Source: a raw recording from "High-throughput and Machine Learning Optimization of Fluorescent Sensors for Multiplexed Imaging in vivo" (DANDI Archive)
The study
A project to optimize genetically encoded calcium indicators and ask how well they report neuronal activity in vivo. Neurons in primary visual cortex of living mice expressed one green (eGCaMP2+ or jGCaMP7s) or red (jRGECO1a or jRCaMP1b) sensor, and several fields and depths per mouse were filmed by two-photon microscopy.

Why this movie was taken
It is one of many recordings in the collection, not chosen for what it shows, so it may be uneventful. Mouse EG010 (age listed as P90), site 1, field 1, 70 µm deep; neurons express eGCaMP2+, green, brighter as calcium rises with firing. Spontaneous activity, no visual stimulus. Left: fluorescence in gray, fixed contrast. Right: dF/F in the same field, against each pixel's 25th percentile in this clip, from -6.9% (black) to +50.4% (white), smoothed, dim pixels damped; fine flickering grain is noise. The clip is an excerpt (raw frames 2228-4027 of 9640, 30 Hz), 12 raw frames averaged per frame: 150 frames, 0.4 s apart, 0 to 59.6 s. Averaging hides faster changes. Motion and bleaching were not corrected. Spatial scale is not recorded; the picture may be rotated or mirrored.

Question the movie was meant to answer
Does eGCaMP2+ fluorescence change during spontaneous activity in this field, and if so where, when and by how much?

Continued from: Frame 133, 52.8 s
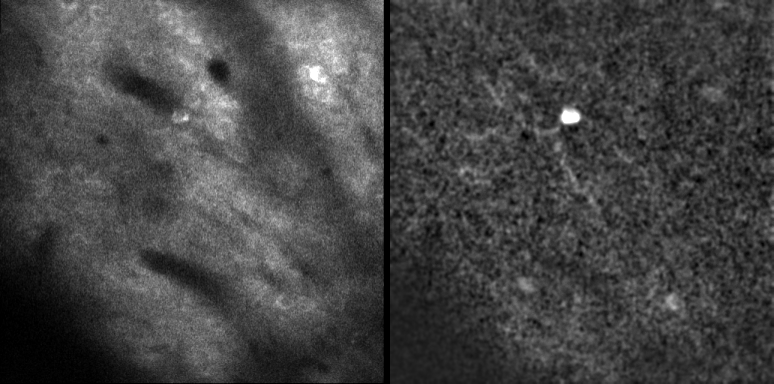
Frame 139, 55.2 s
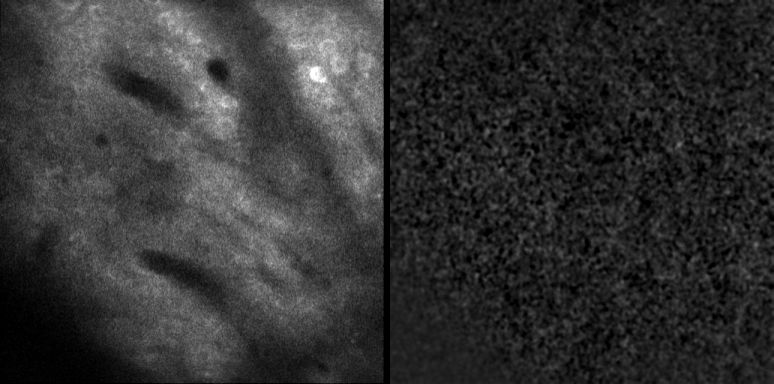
A second neuron joins the vessel-end cell, both clear their calcium within about a second, and the network falls silent. By 53.2 s, a soma well beyond the lower vessel, only weakly raised 0.4 s earlier, passes +50% and shows as a crescent in raw fluorescence. It is a neighbour of the cell that fired at 43.2 to 44.0 s rather than the same neuron, and may be the one weakly active at 40.8 s. The vessel-end soma also remains above +50%, but its processes have already faded, consistent with faster clearance in thin dendrites. A different thin mid-field process lights up without an attached soma.

Tissue-wide dF/F peaks at 53.2 s and drops by 53.6 s, while both somata remain bright, so they do not simply follow it. Shared input is plausible, but a dark patch along the lower vessel suggests slight movement too. By 54.0 s, the second soma has cleared and the vessel-end cell retains two faint lobes, perhaps cytoplasm around its nucleus. No clear firing follows through 55.2 s.

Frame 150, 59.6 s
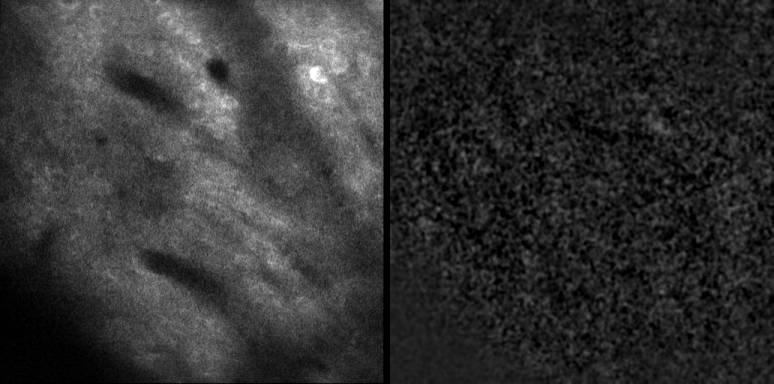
The cortex ends the clip with sparse, moderate firing. At 56.4 s, a mid-field soma rises to about 45%, with a weaker soma and separate thin processes, while the tissue around them stays near baseline. It is fading by 56.8 s and gone by 57.2 s, consistent with calcium clearance after a brief burst.

At 58.0 to 58.4 s, dF/F rises by about 5% across most of the tissue, bringing only weak patches, then largely subsides by 58.8 s. The vessels hold their outlines and the long-bright cell changes little, so a brief neuropil response is plausible, though a small focus shift remains possible.

At 59.2 s three neurons respond together, each at about 30 to 35%, with hardly any broad rise: the dim-band cell active at 18.4 s, the one at the lower vessel's tip and the repeat burster. The far part of the beaded line seen at 18.4 s lights up with the dim-band soma again, which supports, without proving, that it is this cell's dendrite. By 59.6 s only a faint residue remains in that soma.

Across the clip, eGCaMP2+ therefore reports sparse, brief firing: scattered somata and processes sometimes exceed +50%, usually clearing within about a second. The smaller field-wide rises remain unresolved between shared neuropil activity and tissue movement.

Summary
Neurons in the superficial visual cortex of an awake or anaesthetised mouse (state not recorded) keep firing without visual stimulation. Spikes admit calcium, eGCaMP2+ brightens, and buffering and extrusion return it to baseline. Here that cycle is sparse and brief: most somata are silent at any moment, and strong signals usually clear within about a second. The neuron beside the dark corner passes +50% at 4.0–4.4, 6.4–6.8, 34.0 and 39.6–40.0 s, with weaker responses between, and the one at the lower vessel's tip does so at 4.8 and 20.0 s. Others fire in loose groups at 18.4–19.2, 26.8–27.2 and 36.4–36.8 s. Thin processes, probably dendrites or axons, light up with or without a visible soma. Modest tissue-wide rises recur, for example at 3.6, 12.8, 18.4, 26.8 and 39.6 s, and may mix neuropil calcium with small tissue shifts. Quiet spells lie between, as at 13.6, 30.8, 48.0 and 52.0 s.

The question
Partly answered. Fluorescence clearly changes during spontaneous activity in scattered somata and processes. Local signals reach or exceed about +50% at 4.0–4.8, 6.4–6.8, 9.2, 19.2–20.0, 26.4–27.2, 34.0, 39.6–40.0, 43.2–43.6, 50.0 and 52.8–53.2 s. Most also appear in raw fluorescence while the vessels hold still, so movement is an unlikely cause. True peaks are unknown because the display saturates, and dim baselines inflate some values. One spike raised eGCaMP2+ by about 10% in cultured neurons (PMC10441480), so the strong signals probably reflect several spikes, but without electrophysiology the movie cannot count them. Broad rises, from about 5 to 13%, are unresolved. The field appears to shift by about a quarter of a pixel during the larger ones, and light within the vessel outlines often rises too; yet more somata are active during them, and some last over a second.

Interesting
First, the compact structure below the elongated vessel brightens from a streak at 49.6 s to a strong signal at 50.0 s, then is nearly gone by 50.4 s. It could be a local dendritic spike, or a grazed soma. Confidence is low; fast volumetric imaging with sparse labelling would show whether its parent soma fires too.

Second, a few neurons fire repeatedly while most fire rarely, above all the one beside the dark corner and the one at the lower vessel's tip. They could be intrinsically bursty, interneurons or strongly driven. The repeats come from the same places, so I am fairly sure of their identity. Motion-corrected longer recordings, cell-type markers and targeted patch recording would test the cause.

Third, somata fire far more often during the broad rises than in quiet tissue, yet strong cells also fire without one, at 11.2, 20.0, 50.0 and 56.4 s. Arousal might recruit neurons, neuropil and movement together. Confidence is good for the grouping, low for the cause; pupil and locomotion tracking with a calcium-insensitive reference fluorophore would separate them.

